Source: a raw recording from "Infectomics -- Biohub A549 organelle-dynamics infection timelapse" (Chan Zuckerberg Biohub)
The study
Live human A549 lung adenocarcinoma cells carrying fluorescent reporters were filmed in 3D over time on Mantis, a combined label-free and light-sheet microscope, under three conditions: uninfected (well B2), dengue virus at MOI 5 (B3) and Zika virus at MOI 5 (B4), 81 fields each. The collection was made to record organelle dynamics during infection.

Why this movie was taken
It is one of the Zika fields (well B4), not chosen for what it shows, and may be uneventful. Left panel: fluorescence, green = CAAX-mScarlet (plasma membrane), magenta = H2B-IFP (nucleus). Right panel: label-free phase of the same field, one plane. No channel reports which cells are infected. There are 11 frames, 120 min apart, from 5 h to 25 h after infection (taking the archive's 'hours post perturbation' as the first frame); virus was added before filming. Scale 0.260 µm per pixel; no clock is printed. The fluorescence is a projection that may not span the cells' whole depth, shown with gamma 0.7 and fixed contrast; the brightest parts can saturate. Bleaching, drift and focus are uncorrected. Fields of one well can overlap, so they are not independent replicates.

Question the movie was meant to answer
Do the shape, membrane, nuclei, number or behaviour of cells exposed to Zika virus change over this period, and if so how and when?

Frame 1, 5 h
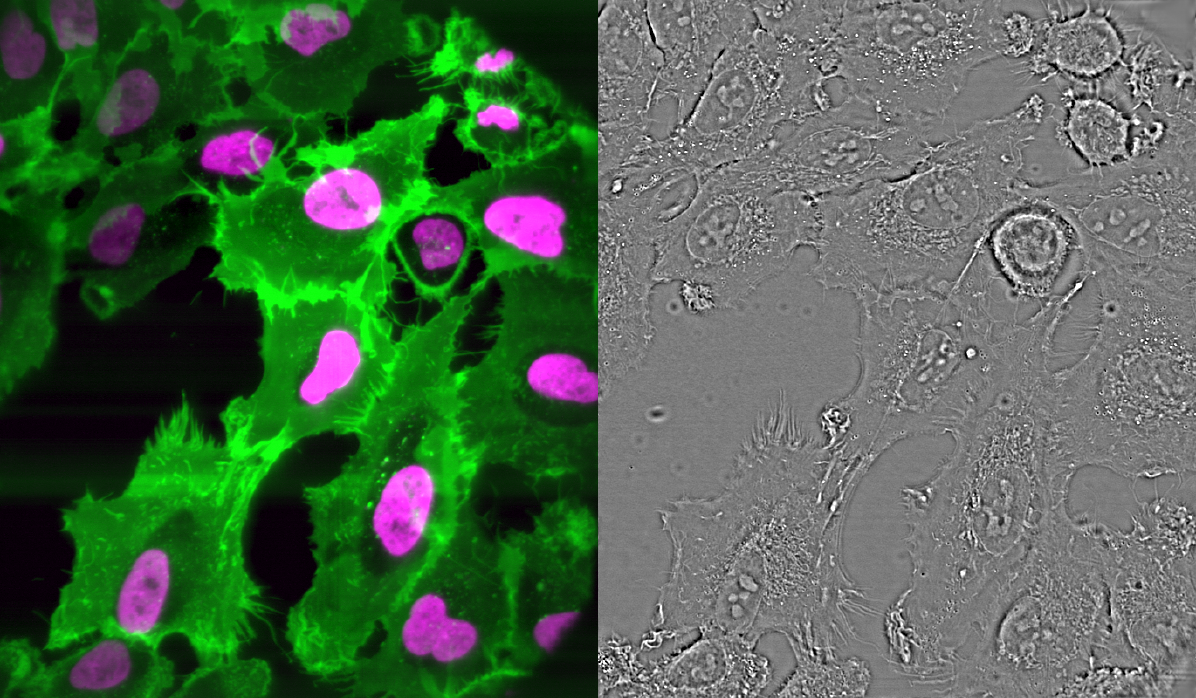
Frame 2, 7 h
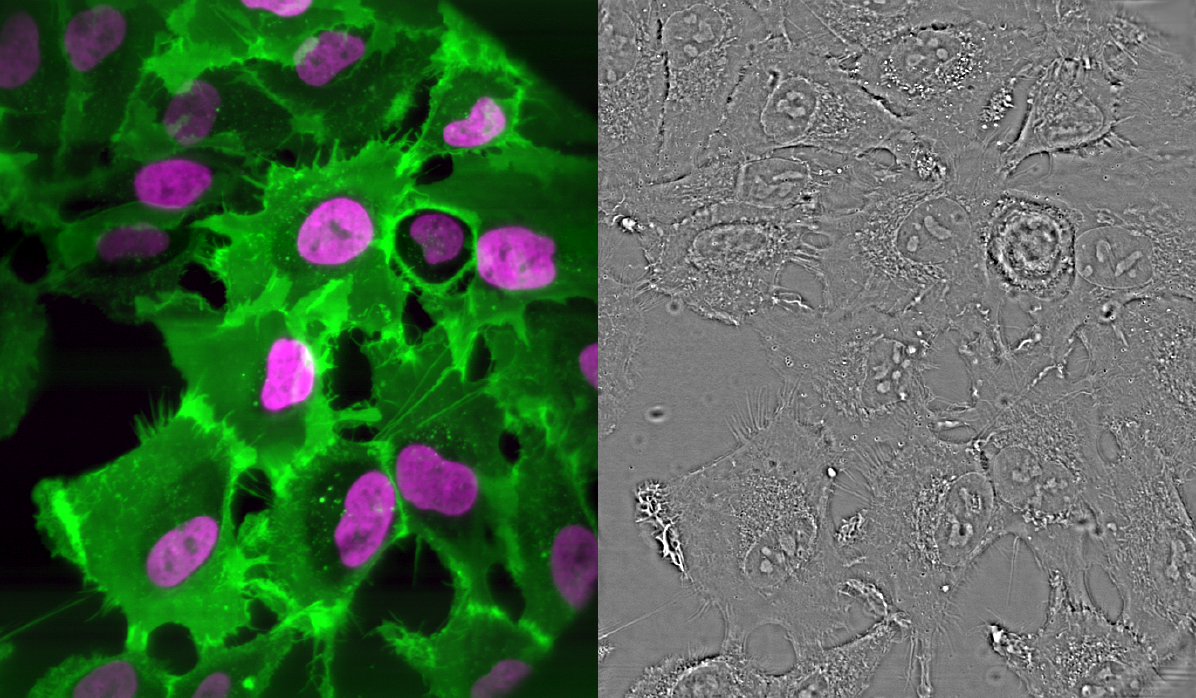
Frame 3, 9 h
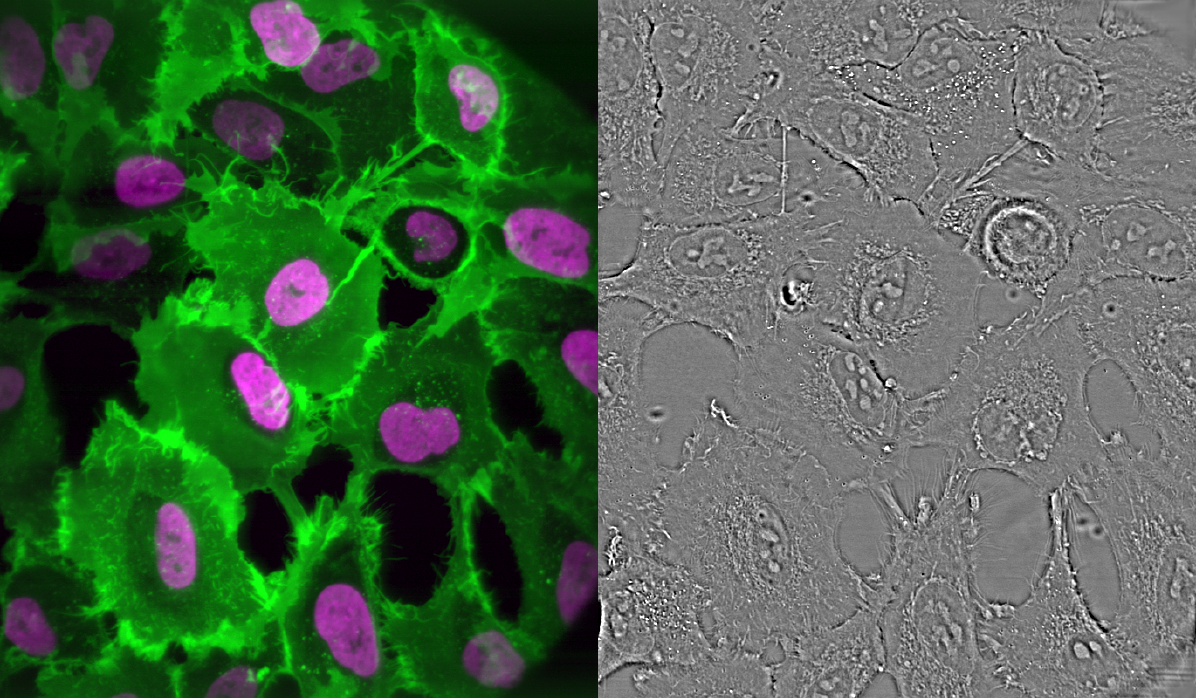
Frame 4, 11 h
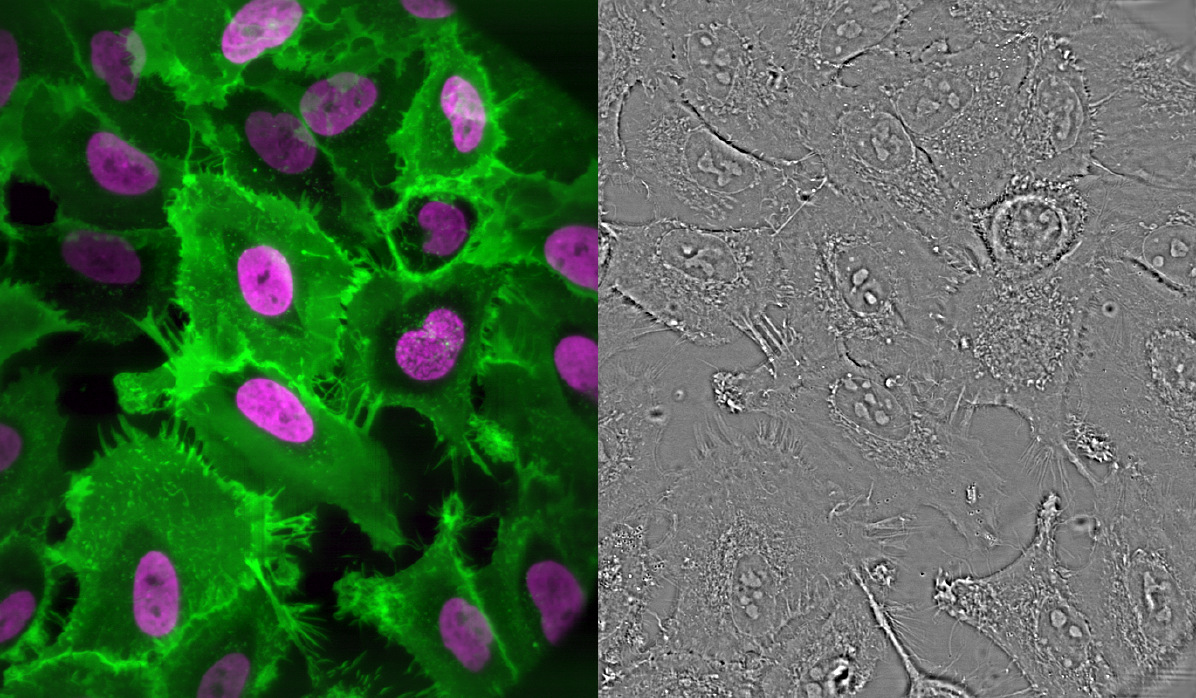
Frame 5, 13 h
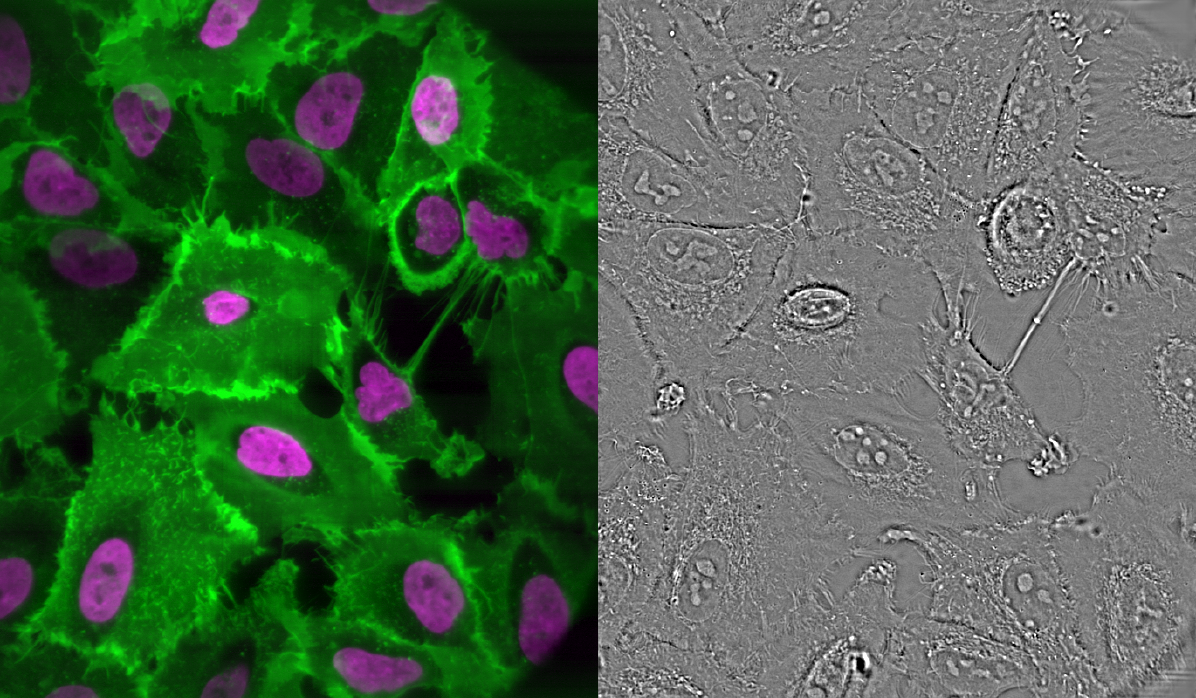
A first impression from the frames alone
A rounded cell survives 20 h among neighbours, and one daughter of an adjacent division then wraps its nucleus around it. Seen: the cell stays round inside a bright CAAX ring in every frame, with an uncondensed, unfragmented nucleus. It neither spreads, divides nor clearly dies. A dim cell moves up beside it at about 15-17 h and has apparently divided by 21 h. At 23-25 h one daughter nucleus is a concave wedge against the ring, with a thin tail beneath it. Established: a crescent-shaped outer nucleus is a feature of cell-in-cell structures. Inference: the cell may be a long-lived, non-adherent cell passed between or captured by neighbours, with late enclosure by a freshly divided daughter. The ring predates this neighbour, so the ring alone is not evidence of a host vacuole, and simple squeezing remains likely. The notes report similar rings in uninfected fields, so a Zika link is unsupported.

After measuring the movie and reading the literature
A ringed cell dents its newly divided neighbour
In one film, one compact cell with a bright edge stays put for 20 hours, and after a neighbour divides one daughter's nucleus lies curved along about a quarter of that edge, which is more likely ordinary squeezing than swallowing, although depth was not available to test this.

The test that would decide this, a z-section showing one or two membranes between the cells, could not be run. What follows is 1 cell pair in 1 of 6 movies.

Seen. A compact cell keeps a bright membrane ring, about 17-20 µm across, around an uncondensed nucleus for 20 hours. A detector found it in 8 of 11 frames and found no equally persistent cell in 5 other movies. It is not always round: at 11 h it is polygonal, and at 5, 13 and 15 h it has a skirt or tail. In 5 of 6 frames from 5 to 15 h, part of its edge, 48-93 degrees, lies within 7.3 µm of cell-free substrate. No second nucleus is seen in its rim. This argues against a host around it early on.

A dim neighbour probably divides between 19 and 21 h. Histone signal of 562 becomes 257 and 356 in two lobed nuclei with a membrane line between them. Mitosis itself was missed. By 23 h one daughter's nucleus is concave and follows 96 degrees of the ring, with no further increase at 25 h. The mother already abutted 52 degrees.

Inferred. The likeliest account is a tall, attached cell against which a soft, newly formed nucleus is moulded. Bent or concave nuclei beside ordinary neighbours are visible in at least one uninfected field. The ringed cell's histone signal halves at 17 h and recovers at 21 h while a bright neighbour is steady, as if the nucleus moves out of the projected depth.

Against this reading. Membrane profiles are mixed: there are several outer peaks at 15 h, and two, 1.8 µm apart, over the wedge's tail at 23 h, although 25 h shows one main band. The histone of the wedge overlaps that band. Late partial enclosure is therefore still possible, at about 10%. The open-edge measure was zero at 11 and 17 h and is unreliable later. Refractile material from 21 h and a lobed nucleus could mean early damage or overlying debris.

Projection. Collapsing depth can make one cell lying over another look like wrapping, and a limited depth can create a dark centre with a bright ring. It could thus produce the appearance of enclosure, but not the concave nuclear outline itself.

The nearest paper opened shows adherent entosis with the inner cell fully covered. In mitotic entosis the entering cell divides, whereas here it would be the host. The record has no paper. No Zika link can be drawn from one cell without an infection reporter.

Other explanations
1. Fully enclosed cell-in-cell from the start, about 4%. For: round outline, ring. Against: substrate beside the edge in 5 of 6 early frames, no host nucleus seen, polygonal at 11 h. Untested: z-section.
2. Late partial enclosure by the daughter at 23-25 h, about 10%. For: concave nucleus with tail, H2B overlapping the membrane band, two peaks at 23 h. Against: only 96 degrees and no increase from 23 to 25 h; single main band at 25 h; other sides border other cells; the mother already abutted the ring. Not excluded.
3. The ringed cell starting to die, or overlain by an apoptotic remnant, from 21 h: about 25%, and compatible with any of the others. For: refractile material, lobed nucleus, H2B fall after 21 h; dying cells nearby. Against: no condensation or fragmentation; the earlier H2B fall at 17-19 h reversed.
4. Concavity is simply lobed early-G1 shape, unrelated to contact, about 10%. For: both daughters were lobed at 21 h. Against: the concave edge follows the ring at 23 and 25 h.
5. Zika effect, under 5% and not testable from 1 cell without an infection reporter. Solidity below 0.85: 4.2% and 3.3% in two Zika fields; 1.6, 0.8 and 3.9% in uninfected; 2.5% in dengue. Zika fields are at the high end, but counts are 1-5 per movie, repeated across frames and with segmentation errors.
6. Artefact of ring or wedge existence, under 2%: seen in fluorescence and the ring also in phase.

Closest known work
- PMC5624876 (opened), nearest: entosis in adherent A431 and MCF7 cells. Same: rounded cell, crescent-like neighbouring nucleus, adherent culture, long time-lapse. Differs: SEM showed the inner cell fully covered and in a vacuole; here the arc is 96 degrees, coverage is untested and the ring borders substrate early. What is left as new is only the sequence in 1 cell pair: a neighbour divides and its daughter's nucleus then curves along a long-standing compact cell.
- PMC5505699 (opened): mitosis-driven entosis. The inner cell enters a neighbour during or shortly after its own mitosis. Here the would-be host divides; no entry is seen.
- PMC7563411 (opened): criteria are cell-in-cell, crescent nucleus and vacuole. Here only a partial crescent is seen.
- PMC10907354 (not opened; abstract): same criteria.
- PMC9376816 (not opened; abstract): nuclei deform around slender collagen-like obstacles, a distant precedent for moulding.

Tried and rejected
- My earlier wording that the profile shows 'one membrane band' was too strong: several profiles at 15 and 23 h show more than one peak. It no longer counts as evidence against enclosure at 23 h.
- The ring alone as evidence of a host vacuole: rejected, because it faces bare substrate in 5 of 6 early frames.
- Dimming of the ringed nucleus as bleaching only: rejected, because the signal recovers at 21 h.
- Solidity as a Zika marker: rejected. Counts are small, frames are not independent, and the gallery of 28 of 59 low-solidity objects from the 5 other movies includes smooth nuclei segmented wrongly.
- Open-edge measure after 15 h: not used, because gap level (0.011-0.038) approaches dim cytoplasm.
- Literature searches on Zika with cell-in-cell and on indentation by a neighbour gave no direct match. This is not proof of absence.
- Not run: z-sections (stack not provided), later frames (none), lysosome or vacuole markers (none), infection status (no reporter).

